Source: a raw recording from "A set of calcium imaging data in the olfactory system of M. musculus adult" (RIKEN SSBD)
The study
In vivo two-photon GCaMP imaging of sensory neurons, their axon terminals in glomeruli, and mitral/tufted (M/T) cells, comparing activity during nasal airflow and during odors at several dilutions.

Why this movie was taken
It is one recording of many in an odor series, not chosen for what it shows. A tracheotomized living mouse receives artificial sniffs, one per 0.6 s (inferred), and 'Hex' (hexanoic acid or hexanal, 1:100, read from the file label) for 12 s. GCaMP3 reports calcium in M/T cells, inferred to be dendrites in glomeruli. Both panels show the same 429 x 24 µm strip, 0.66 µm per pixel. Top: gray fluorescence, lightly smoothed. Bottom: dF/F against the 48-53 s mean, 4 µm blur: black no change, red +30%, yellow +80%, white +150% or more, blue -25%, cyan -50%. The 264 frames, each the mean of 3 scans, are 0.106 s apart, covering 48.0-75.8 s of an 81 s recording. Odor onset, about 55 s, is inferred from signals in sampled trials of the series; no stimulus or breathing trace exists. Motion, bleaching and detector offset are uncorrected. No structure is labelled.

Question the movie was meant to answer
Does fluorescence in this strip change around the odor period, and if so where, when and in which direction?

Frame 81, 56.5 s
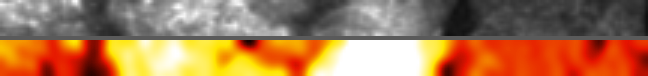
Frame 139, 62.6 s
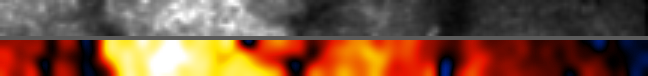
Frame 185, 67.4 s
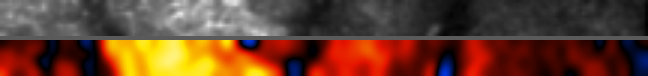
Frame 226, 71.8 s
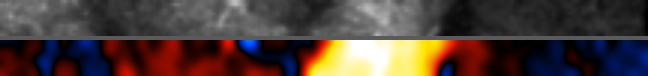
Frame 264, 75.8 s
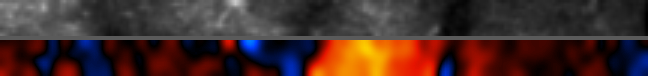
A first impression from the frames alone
M/T tufts in the smaller territory go nearly silent as odor ends, then rebound sniff by sniff to about twice their late-odor peak. Seen: this territory peaks near 200% on the first sniffs and fades to peaks of about 65-70% by 60 s. It misses the sniff due near 67.5 s, falls to about 12% at 67.9 s, returns near 75% at 68.1-68.2 s, grows to about 145% by 70.0 s, and still pulses near 95% at 75.4 s. The larger territory still pulses at 67.6 s and then collapses, so the two swap rank. Earlier notes report the same order in three repeats. Established: strong odor can adapt receptor neurons or drive them into depolarization block, and interneurons can inhibit axon terminals. Inference: a sensitive receptor is overdriven at 1:100 and recovers as residual Hex thins, so its output would be largest at intermediate concentration. Alternatives are release from lateral or presynaptic inhibition as the larger neighbour falls silent, or intrinsic after-excitation. The missed sniff is the least explained part, because simple recovery from block should not need a near-silent sniff first. It could mark a brief offset inhibition or a momentary gap in odor delivery.

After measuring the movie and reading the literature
One odor patch skips a sniff, then surges
In one imaged field of a mouse smelling a strong odor, one patch of brain-output dendrites showed no visible response to a single sniff as the odor ended, then answered the following sniffs about twice as strongly as during the odor while the bigger patch beside it went quiet, in 4 of 4 recordings; why is untested.

What could not be tested comes first: there is no odor or airflow trace, no sensory-axon recording of this glomerulus, no lower dilution and no blank trial. The cause is therefore open. What is seen comes from 4 trials of one field, one odor and one dilution.

Two neighbouring dendritic territories of mitral/tufted cells respond to strong Hex. The larger pulses at about 130% with each sniff. The smaller starts very strongly, fades to about a quarter of its early signal (0.24-0.30, against 0.82-0.91 in the larger) and pulses at about 67%. As the odor ends, the smaller territory shows no rise on one sniff in 4 of 4 trials, although 0 of 52 earlier odor sniffs gave so small a rise. Its next peaks in the main movie are 78, 125, 139 and 140%, and it still reaches 95% eight seconds after the odor. The larger drops to about 20%. The 0.60 s rhythm continues across the gap.

Two details change the first reading. The added signal per sniff is largest on the second resumed sniff in 4 of 4 (81-93%, against 24-42% late in odor), so the longer climb is mostly summation (inference). And the larger territory also nearly fails at offset, with 3-19% against at least 40% before (4 of 4). The silent sniff may therefore reflect a dip in the odor arriving as well as a property of the smaller territory. A weak far-right territory rises on that beat beyond all its late-odor beats in 3 of 4 trials, but not in the main movie; this argues against a pause in sniffing.

The raw-data treatment does not explain it. Registered gray fluorescence repeats the pattern, the frames are short relative to a sniff, and the blur is narrow relative to the territory. The display clips the onset and slightly clips the rebound. The excerpt ends at 75.8 s, so the rebound's end is unseen. The rise measure cannot exclude a small response hidden in the decay.

Adaptation or overdrive of a sensitive receptor followed by recovery on residual odor is my first choice (about 45%), ahead of release from inhibition (28%) and a valve transient (18%).

The nearest paper opened, PMC11908152, shows that sensitive mitral/tufted glomeruli often respond less at high concentration. Left as new, within an incomplete search, is the skipped sniff followed by the sniff-locked takeover. The source paper was not located and may plot these trials.

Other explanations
1. Release from lateral or presynaptic inhibition (about 28%). For: swapped rank in 4 of 4; far-right transient; inhibition is required in PMC11908152's model of falling high-dose responses. Against: the larger territory is already falling during the silent beat; the two territories pulse together during odor (correlation 0.74-0.81), giving no sign of fast antagonism, though shared sniff drive can mask it. Slow inhibition stays open, and unseen glomeruli could supply it. It still needs residual odor.
2. Odor-delivery transient at valve switching, then residual odor (about 18%, raised from 12%). For: the larger territory's offset beat is also small in 4 of 4, so odor reaching the nose may simply have dipped on that beat. Against a pause in sniffing: the far-right rises in 3 of 4. Against a second full pulse: the larger territory never recovers. Untested without a trace.
3. Intrinsic after-excitation or cortical feedback (about 7%). Against: many cycles locked to the sniff.
4. Motion, focus, bleaching, averaging or display (under 2%). Registered gray agrees; bleaching cannot brighten; 0.106 s frames resolve a 0.6 s beat; the 4 um blur is far narrower than the territory.

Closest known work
Nearest opened: PMC11908152 (passages at search words). Mitral/tufted glomeruli of awake mice; nearly half rise then fall with concentration, more so in sensitive glomeruli. Same: weaker output at high dose in some glomeruli. Differs: compared across trials, and the authors say their decrease is not rapid adaptation, whereas here the response fades within the odor. No skipped sniff or post-odor rebound in the passages read.
PMC8059884 (opened at words): glutamate input to M/T dendrites adapts more at the highest concentration; no offset rebound in the passages read.
PMC3578271 (opened at words): juxtaglomerular neurons with OFF responses and rebound spiking after inhibition; interneurons, not an odor-excited M/T territory.
PMC4585128 (opened at words): prolonged odor reduces later glomerular responses for minutes through peripheral adaptation, the opposite sign afterwards; cites Lecoq et al. 2009 (not opened) for fast peripheral adaptation at high concentration.
PMC3610170 (opened at words): offset responses from sniff bursts; here the period stays 0.60 s.
PMC7073388 (opened at words): no offset rebound in the passages read. PMC4219419 (opened): no match to the words sought.
Left as new, as far as searched: one missed sniff, then a sniff-locked post-odor rebound larger than the late-odor response, beside a neighbour that stops.

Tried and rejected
Motion and focus: registration in four movies and registered traces keep the event. Repeated frames: none; saturation of the smaller territory negligible in the gray panel. Sniff-rate change: none. Suppression below baseline: not seen. Fast antagonism between territories in odor: not seen; they correlate positively. Colour decoding failed on script errors in checks and was redone in a check. Offset, depolarization-block and rebound searches gave no matching report; checks were refused because no searches were left, so the literature check is incomplete.

